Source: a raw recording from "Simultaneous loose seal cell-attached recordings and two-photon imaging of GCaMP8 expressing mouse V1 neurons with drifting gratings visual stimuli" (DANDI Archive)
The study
The authors compare how quickly and sensitively green calcium sensors (jGCaMP8s/m/f, jGCaMP7f, XCaMP-Gf) report action potentials in mouse visual cortex.

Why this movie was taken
It pairs imaging with one neuron's spikes. AAV-delivered jGCaMP8s (brighter when calcium rises) labels layer 2/3 cell bodies and neuropil in a lightly anaesthetised male mouse, logged depth 92 µm. The recorded pyramidal neuron is about 41% from left, 70% from top of each panel. Top: fluorescence, fixed contrast. Bottom: dF/F against each pixel's 25th percentile in the clip, black -20.6%, white +163.6%, smoothed. Pixels 0.42 µm. Imaged at 122 Hz, 30 frames averaged (about 0.25 s per frame), 0 to 59.52 s; faster changes are blurred. Motion-corrected by the authors; no bleaching correction stated. Full-field 1 Hz gratings last 2 s, starting every 4 s from 1.7 s: 315, 135, 135, 315, 0, 225, 180, 0, 45, 225, 90, 135, 180, 45, 315°; the last outlasts the clip. Pipette spikes (approximate): 2.4 s (2), 14.6, 14.9, 32.1 (3).

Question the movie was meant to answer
Does fluorescence in the recorded neuron, other cell bodies or neuropil change around its spikes or the gratings, and if so when and where?

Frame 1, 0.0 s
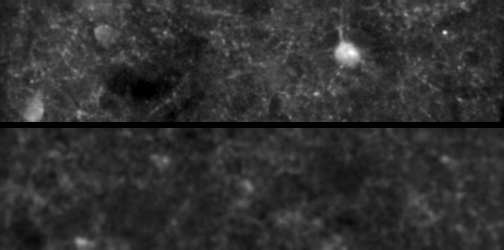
Layer 2/3 of mouse visual cortex is a dense mesh of axons, dendrites and synapses (the neuropil) surrounding pyramidal cells and interneurons. Known physiology is that grating input depolarises orientation-tuned cells, spikes open voltage-gated calcium channels, and calcium binding brightens jGCaMP8s. In dendrites and boutons, synaptic input and passing spikes can raise calcium without a local soma firing. The experiment asks whether the pipette-recorded neuron's few spikes, and the full-field gratings, produce visible signals here.

No grating and no spike is listed yet, so this is probably spontaneous activity under light anaesthesia, although the clip is cut from a longer recording and an unlisted grating just before it cannot be excluded. The recorded pyramidal cell is barely distinguishable from its surroundings, as expected if its resting calcium or sensor expression is low. Three other somata stand out, the brightest with a process leaving it, but none is clearly raised in dF/F. Their brightness is therefore baseline, probably reflecting sensor level, resting calcium or both, rather than a transient now. The large dark area beside the recorded cell is probably a blood vessel or its shadow.

The neuropil is not silent: a few small patches sit modestly above their own baseline, including one over a bright process near the soma at the tissue edge. These are probably local dendritic or axonal calcium events, though noise could contribute to the weaker ones.

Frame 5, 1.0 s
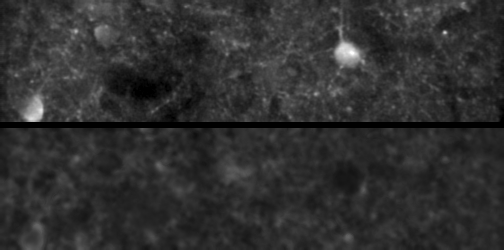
Individual neurites are firing brief, spontaneous calcium events in the neuropil before any grating or listed spike. To one side of the brightest soma, a thin process brightens abruptly by 0.5 s, is much dimmer at 0.7 s and is nearly gone by 1.0 s. A shorter segment beside the dark vessel-like area appears only around 0.2 s. Such elongated, sub-second transients probably reflect spikes or synaptic input in axons or dendrites whose somata lie elsewhere, with jGCaMP8s dimming as calcium is cleared. A broader patch above the recorded neuron is slower, still weakly raised at 1.0 s.

The soma at the tissue edge brightens gradually, and its dF/F rise forms a rim around a darker centre. That fits a modest cytoplasmic calcium rise with sensor excluded from the nucleus, though slight movement through focus could do the same. The recorded neuron and the brightest soma show no clear rise, so this neuropil activity does not require either to fire.

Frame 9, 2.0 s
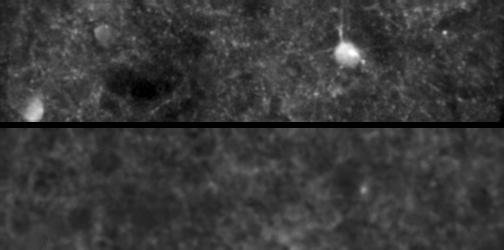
Spontaneous calcium events continue in individual neurites until the first grating, and the neuropil then begins to lift more broadly. The patch above the recorded neuron flares into an elongated streak at 1.2 s and fades by 2.0 s, so it was building towards a fresh event rather than simply decaying slowly, as I suggested. At 1.5 s a curved process between the recorded cell and the brightest soma lights briefly, while a diffuse patch beyond it rises and outlasts it. A dendritic branch or axon feeding several fine processes could explain this, but shared input could too. A point beside the brightest soma stays raised without the soma following, which suggests a local bouton or dendritic segment.

The soma at the tissue edge peaks at 1.2 s, near 50% above its baseline, and is about half spent by 2.0 s, when it no longer stands out from its surroundings; this fits calcium clearance. By then, just after the 1.7 s onset, many areas are faintly brighter, perhaps early visual input, though one frame cannot establish that. The recorded neuron shows no clear rise before its 2.4 s spikes.

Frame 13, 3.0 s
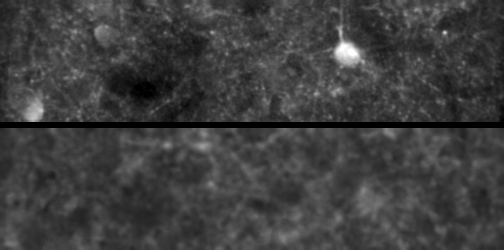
The recorded neuron now reports its two spikes. At 2.5 s, just after the 2.4 s firing, its soma brightens faintly as a rim around a darker centre, then is nearly back to the surroundings by 2.7 s and lost at 3.0 s. Spike-triggered calcium entry probably fills the thin cytoplasm while the nucleus excludes sensor; averaging blunts the peak. Because the spikes fell during the 315° grating, the drive could be visual or spontaneous.

A triangular, soma-sized patch beside the brightest soma rises from 2.2 s, peaks around 2.5 s and wanes by 3.0 s. This is probably a dim pyramidal cell firing during the grating. The point I called a local bouton or dendritic segment sits at its corner, so it may belong to this cell.

At 3.0 s, fine linked processes on the far side of the vessel-like area flare abruptly, probably an axon or dendrite with brighter swellings. The brightest soma only creeps up, by about a fifth at 3.0 s, without a sharp transient, so response size and timing remain cell-specific.

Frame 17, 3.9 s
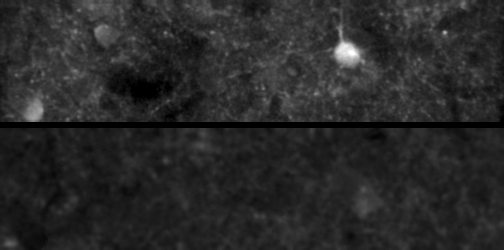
The neuropil falls quiet as the 315° grating ends at 3.7 s. The broad lift persists through 3.4 s, then drops by 3.7 s and almost everywhere by 3.9 s. This supports visual input as its cause: many axons and dendrites were probably active together, and their calcium clears once the drive stops. One trial cannot exclude a brain-state change, and stray screen light could add to the drop.

Within that shared rise, individual elements fire again. The linked processes beyond the vessel-like area dim at 3.2 s, flare again at 3.4 s and fade, suggesting repeated spikes or input. The triangular, probably pyramidal cell also brightens anew at 3.4 s and stays slightly raised at 3.9 s, probably because it had more calcium left to clear. A spot beside the tissue-edge soma, bright since 2.2 s, peaks again at 3.4 s, about one second after its 2.5 s peak, perhaps following the 1 Hz grating. That soma keeps falling, to about 10% below its baseline by 3.9 s, so the spot is probably a separate neurite.

The recorded neuron shows no clear rise, matching its lack of spikes here.

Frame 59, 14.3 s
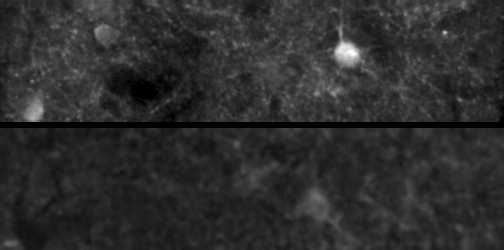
The neuropil response now repeats with the stimulus. Axons and dendrites are broadly raised during both 135° gratings, from 5.7 and 9.7 s, fall below their reference level within about two seconds of each offset, and lift again by 14.3 s under 315°. This strengthens the case for visual drive, though stray screen light could still contribute. A soma-sized patch between the recorded cell and the brightest soma rises in all three gratings, so it may be a dim cell or dense local neuropil responding to both directions.

Two somata keep different timing. One near the tissue-edge soma brightens at 11.8 s, as the grating ends, peaks at 12.1 s and decays over about a second. It also brightened around 8.1 s, just after the previous 135° grating ended, so this is probably an offset response. The soma above the vessel-like area flares at 13.3 s, between gratings, slightly more at its rim than its centre, probably spontaneous spiking that fills its cytoplasm with calcium. A bouton-sized point below the brightest soma flashes at 13.8 s.

The recorded neuron shows no clear rise, and its 14.6 s spike has yet to come.

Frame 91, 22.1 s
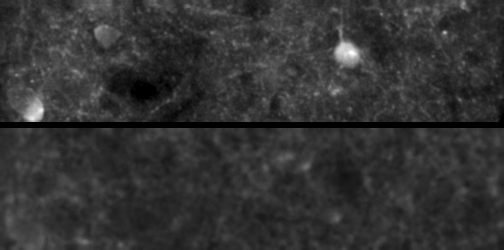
Axons and dendrites now respond to two further directions. The neuropil is broadly raised through most of the 0° grating (17.7 to 19.7 s), collapses by 20.2 s as calcium clears, stays low through 21.2 s and lifts again under 225°. The rise scales with the tissue's own brightness and is smallest in the dark vessel-like area, which weakens the stray-light explanation I raised, since added light should lift all tissue equally. A branching neurite near the tissue-edge soma follows both gratings, while the brightest soma changes only modestly.

Other cells keep their own timing. A soma-sized body cut by the field edge flares at 19.7 s and fades within a second, probably late visual spiking. The tissue-edge soma stays low under 315°, then rebounds to about 45% above baseline at 16.7 s. Near 21.6 s it brightens together with its process, before the neuropil lifts; this fits spikes spreading into a dendrite, beginning at or just before grating onset.

The recorded neuron shows a faint crescent at its rim at 14.8 and 15.0 s, just after its single spikes at 14.6 and 14.9 s, barely above neuropil that is itself rising under 315°. It is probably a weak single-spike signal; no clear rise follows, matching its silence.

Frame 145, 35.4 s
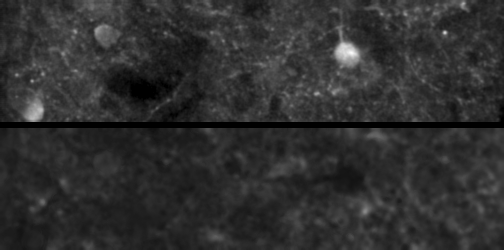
The recorded neuron fires a three-spike burst at 32.1 s and reports it clearly: no rise at 32.0 s, a rim around a darker centre that peaks at 32.2 s and is still plain at 32.5 s, only a trace by 33.0 s. Calcium outlasts the 2.4 s pair's, as expected if the extra spike loads more calcium, and the soma is readable because the neuropil is falling. The burst came 0.4 s after the 0° grating ended, so it was spontaneous or an offset response. The tissue-edge soma also brightens at 32.2 s, perhaps through shared drive; its largest rise so far came at 28.5 s, after the 180° grating ended.

Axons and dendrites responded most strongly so far to that 180° grating (26 to 28 s). After 0° they fall below their reference level by 33.4 s and recover under 45° from 33.7 s. The dip resembles those before earlier gratings, and a reference taken from the clip's lower quartile makes such dips expected, so it probably shows calcium cleared between stimuli rather than a special network state. By 35.4 s the neuropil is raised again, with two linked spots near the tissue-edge soma sustained since 34.4 s.

The soma above the vessel-like area flares as a rim at 34.9 s, this time during a grating, so visual drive may also engage it.

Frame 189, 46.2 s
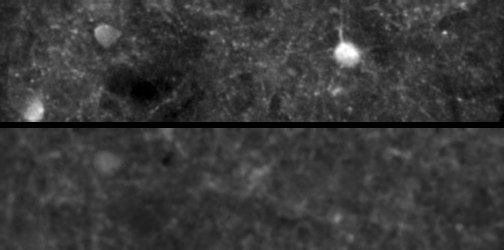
The 90° grating (41.7 to 43.7 s) drives the strongest sustained cellular response yet. The soma above the vessel-like area, already slightly raised from 41.3 s, brightens as a rim by 42.3 s; its centre overtakes the rim by 43.3 s and stays raised as the rim fades, still faintly at 46.2 s. Some sensor is therefore probably in its nucleus, where calcium rises and clears later, rather than fully excluded as I assumed, though out-of-focus cytoplasm could contribute. A neuron cut by the field edge responds too, with its branching dendrite; another soma at that edge had flared briefly at 40.1 s, just after the 225° grating.

The dendrite is bright at 42.8 s, dimmer at 43.3 s and bright at 43.8 s, as is an oval, soma-like body beside the vessel-like area. A patch beside the brightest soma does the opposite. This fits different phase preferences for the 1 Hz grating, although two cycles are few; larger somata probably smooth the modulation by clearing calcium slowly. The brightest soma itself rises by about 30% and wanes slowly.

Neuropil falls below reference by 45.7 s and recovers under 135°. A small body near the brightest soma flares at 45.0 s, probably spontaneously. The recorded neuron shows no clear rise, matching its silence.

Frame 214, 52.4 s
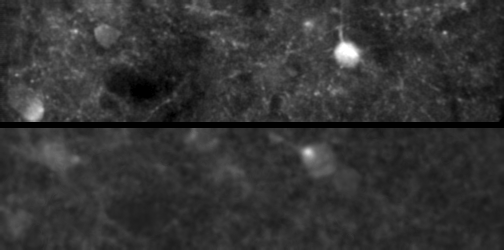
The network swings from quiet to strongly driven and back. Axons and dendrites sink below reference by 49.4 s, between gratings, begin recovering just after 180° starts at 49.7 s, peak around 51.4 s and fall by 52.4 s. In the dip the brightest soma and the soma above the vessel-like area stand out because both are still about a fifth above their own baselines at 49.2 s, after slow declines. Light loss alone would dim them with the neuropil, so this favours calcium clearing faster from fine processes than from these cell bodies, though a slow focus shift is not excluded.

Individual cells escape this shared rhythm. A soma beside the vessel-like area flares at 48.5 s and is nearly gone by 48.9 s, probably a brief spontaneous burst. A soma-sized patch rises during 180° and outlasts the neuropil, suggesting a dim, visually driven cell.

At 52.4 s a body beside the brightest soma's process lights with an intense corner spot and thin process, probably spikes invading a proximal dendrite; it lies on the opposite side of that soma from the earlier triangular cell, so it is a different cell. The recorded neuron stays silent, without a clear rise.

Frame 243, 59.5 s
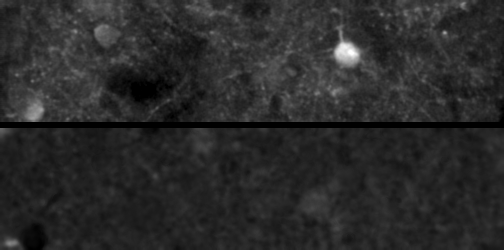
The tissue-edge soma is held low under 315°, but gratings do not suppress it in general. It rises to about 20% above its baseline at 55.1 s, during the 45° grating, drops back below it from 55.6 to 56.1 s, recovers by 56.6 s in the gap, and is already falling again by 57.6 s, before 315° begins. It then stays dark throughout 315°, its process dim too by 59.5 s, as it was in the two earlier 315° gratings. This neuron is probably spontaneously active and may be inhibited by that direction, so calcium drains from soma and dendrite, although chance timing of its own bursts could mimic it.

The surrounding neuropil, raised at 55.1 s and falling by 55.6 s, sinks to a trough by 57.6 s and recovers by 58.0 s. Under 315° it then holds level, peaks at 59.0 s and falls by 59.5 s with the grating still on, perhaps following the 1 Hz cycle. The linked processes beyond the vessel-like area flare at 58.8 s, as they did under 315° at the start, so they may prefer this direction. A small spot below the brightest soma lights in both gratings, probably driven synaptic or axonal activity, and the soma-sized patch between that soma and the recorded cell stays slightly raised at the end. The recorded neuron remains silent, without a clear rise.

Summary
Layer 2/3 combined a shared, stimulus-locked rhythm in its neuropil with largely independent timing in its neurons. Spikes, and in neurites synaptic input too, admit calcium that brightens jGCaMP8s; clearance dims it. Before 1.7 s, single neurites flashed, probably spontaneously. The neuropil as a whole then rose with each of the fifteen gratings, most under 90° and 180°, and fell between most of them, often below its reference level, as at 5.7, 33.4 and 57.6 s. Because the reference is each pixel's lower quartile, such dips are expected between stimuli and need no network down-state. Reliable neuropil responses to gratings are known in this layer [PMC5519560].

The recorded neuron showed brief cytoplasmic rises after its spikes at 2.4 and 32.1 s, and a barely visible one after 14.6 and 14.9 s. The soma above the vessel-like area responded strongly to 90° (42.3 to 46.2 s) but also flared between gratings at 13.3 s. A soma near the tissue edge brightened just after gratings ended (8.1, 12.1, 44.3 s), probably an offset response. The tissue-edge soma was low in all three 315° gratings but rose in others. The brightest soma changed slowly and modestly, by at most about 40%, so bright resting fluorescence did not mean strong visible activity.

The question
Largely answered. The recorded neuron brightened faintly at 2.5 s after two spikes, and more clearly at 32.2 s after three, fading by about 3.0 and 33.0 s. After its single spikes a faint rim appeared at 14.8 and 15.0 s, smaller than either event but above every spike-free frame, so single-spike detection at this averaging is marginal. It showed no clear grating response of its own beyond the surrounding neuropil.

Neuropil answers most clearly: it rose broadly with gratings and fell after offset (3.4 to 3.9 s, 19.7 to 20.2 s, 51.4 to 52.4 s). The rise scaled with tissue brightness and was smallest in the dark vessel-like area, which argues against stray screen light. Other somata changed during gratings (42.3 s), just after them (12.1 s) or between them (13.3, 48.5 s). Directions had one to three trials each, so tuning is unresolved.

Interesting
1. The tissue-edge neuron may be suppressed by 315° specifically. It fell from about 25% to below baseline during the first, stayed low through the second and third, and rebounded to about 40% at 4.4 and 16.7 s after the first two; its process dimmed with it. It rose during 225°, 180° and 49.7 s onset, so gratings in general do not suppress it. Low to moderate confidence, as it was already low before the second and third. Test with repeated gratings and recording of its spikes and inhibition.

2. A small site below the brightest soma responded strongly to 180° (about 26 and 50 s) and 225° (about 23 and 39 s) but weakly to 0° (about 18 and 30 s), suggesting direction-selective input or a tuned neurite. However, 45° gave a weak then a very strong response, so brain state may set its gain. Low to moderate confidence. Test with randomised repeats and local field potential recording.

3. The soma above the vessel-like area kept a filled, raised centre after its rim faded, with the centre peaking slightly later (about 43.5 s) and decaying more slowly, perhaps nuclear calcium linking activity to transcription. In cultured hippocampal neurons calcium crosses the nuclear envelope without measurable delay [PMC1950097], so sensor or buffering differences may set the lag. Low confidence, since out-of-focus cytoplasm could mimic it. Test with a nuclear marker and z-stacks.

